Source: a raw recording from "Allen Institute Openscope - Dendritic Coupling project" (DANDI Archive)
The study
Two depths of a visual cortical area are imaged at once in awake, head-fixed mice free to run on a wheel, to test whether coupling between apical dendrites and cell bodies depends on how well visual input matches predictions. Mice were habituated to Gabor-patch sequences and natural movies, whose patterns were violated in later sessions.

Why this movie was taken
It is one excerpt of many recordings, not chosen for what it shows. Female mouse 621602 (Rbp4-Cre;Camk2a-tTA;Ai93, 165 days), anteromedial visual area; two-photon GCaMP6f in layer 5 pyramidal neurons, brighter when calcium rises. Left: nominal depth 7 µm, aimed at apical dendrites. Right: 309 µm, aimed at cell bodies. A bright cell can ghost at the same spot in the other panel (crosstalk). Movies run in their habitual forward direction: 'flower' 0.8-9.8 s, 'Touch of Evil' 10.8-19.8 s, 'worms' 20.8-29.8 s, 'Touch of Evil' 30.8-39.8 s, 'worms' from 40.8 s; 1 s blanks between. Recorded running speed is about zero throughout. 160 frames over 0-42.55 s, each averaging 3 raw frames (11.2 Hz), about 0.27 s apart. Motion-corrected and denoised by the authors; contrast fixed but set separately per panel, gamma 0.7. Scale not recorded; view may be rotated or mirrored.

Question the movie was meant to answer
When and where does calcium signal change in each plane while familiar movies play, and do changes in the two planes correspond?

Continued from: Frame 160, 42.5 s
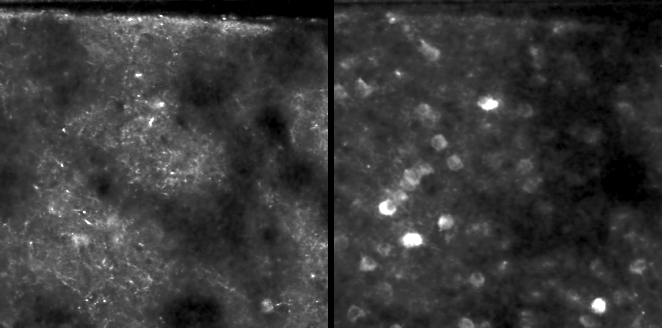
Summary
Layer 5 pyramidal neurons integrate input near the soma and in an apical tuft; back-propagating spikes or dendritic calcium spikes can join the two. GCaMP6f reports the calcium that follows. In this stationary mouse, both compartments were mostly quiet at first, with brief, scattered transients during 'flower' (1.6-4.8 s). A tuft patch and a small deep source rose together at 10.7-11.0 s, at or just before the onset of 'Touch of Evil', and a long superficial dendrite fired abruptly from 15.5 to 17 s. Tuft segments flared at 20.6 s, just before 'worms', and two-plane events followed at 21.4-21.9 and 26.0-26.5 s. Scattered somata fired together at 24.6 s, and about ten tuft sites followed at 25.2-25.4 s. The repeated 'Touch of Evil' brought successive somata and tufts from 31.6 to 35.1 s. From 38.0 s, changing sets of cells fired through the movie's end, the blank and the second 'worms', with tuft flares at 38.5-38.8, 39.6-39.9, 40.9-41.2 and 42.0-42.5 s. Most signals faded within about a second.

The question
The movie answers this partly. Calcium changes were sparse until 38 s and dense afterwards. The planes correspond for some cells. One mottled soma and three separated tuft segments rose together at 21.9, 39.9 and 42.0 s, and a tiny deep punctum rose with distant superficial puncta at 10.4, 20.3 and 25.2 s. Other matches did not repeat: the small deep source of 11.0 s fired again at 32.1, 33.7 and 40.4 s without most of its earlier tuft partners. Some events seemed confined to one plane, such as the long dendrite at 16 s. Matching round glows are probably crosstalk, whereas sharp tuft segments away from bright somata are probably real. No trunk connects the planes, so even repeated co-timing cannot fully exclude shared input. Links to movie content remain unproven: several events began before movie onsets, and different cells fired at matching times in the two 'Touch of Evil' presentations.

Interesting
1. The mottled soma and its three tuft segments rose together in all three of the soma's strong bursts, but not in its weak rise at 2.1 s. This probably shows one neuron whose strong bursts reach its tuft while weak ones fade, as reported in V1, where about 40% of somatic events are lost on the way (PMC6974354). I am fairly confident of the pairing, less so of its cause. Tracing the trunk and stimulating the soma optogenetically would test it.

2. Tuft segments rose and dimmed before co-active somata at 26.0-27.0 and 40.9-41.5 s, and dimmed first at 22.5 s. Somatic calcium signals are generally slower than dendritic ones (PMC6974354), so this does not show where events start. I am moderately sure of the timing. Voltage imaging or faster scanning of a traced cell would settle the direction.

3. Firing became denser and stronger after 38 s and continued through the blank. The mouse was not running, though the wheel record dips slightly backward (-1 cm/s) at about 38-40 s, so a small posture or arousal change could have raised excitability. I am confident in the increase but not its cause. Pupil size, facial movement and more repeats could distinguish internal state from movie drive.

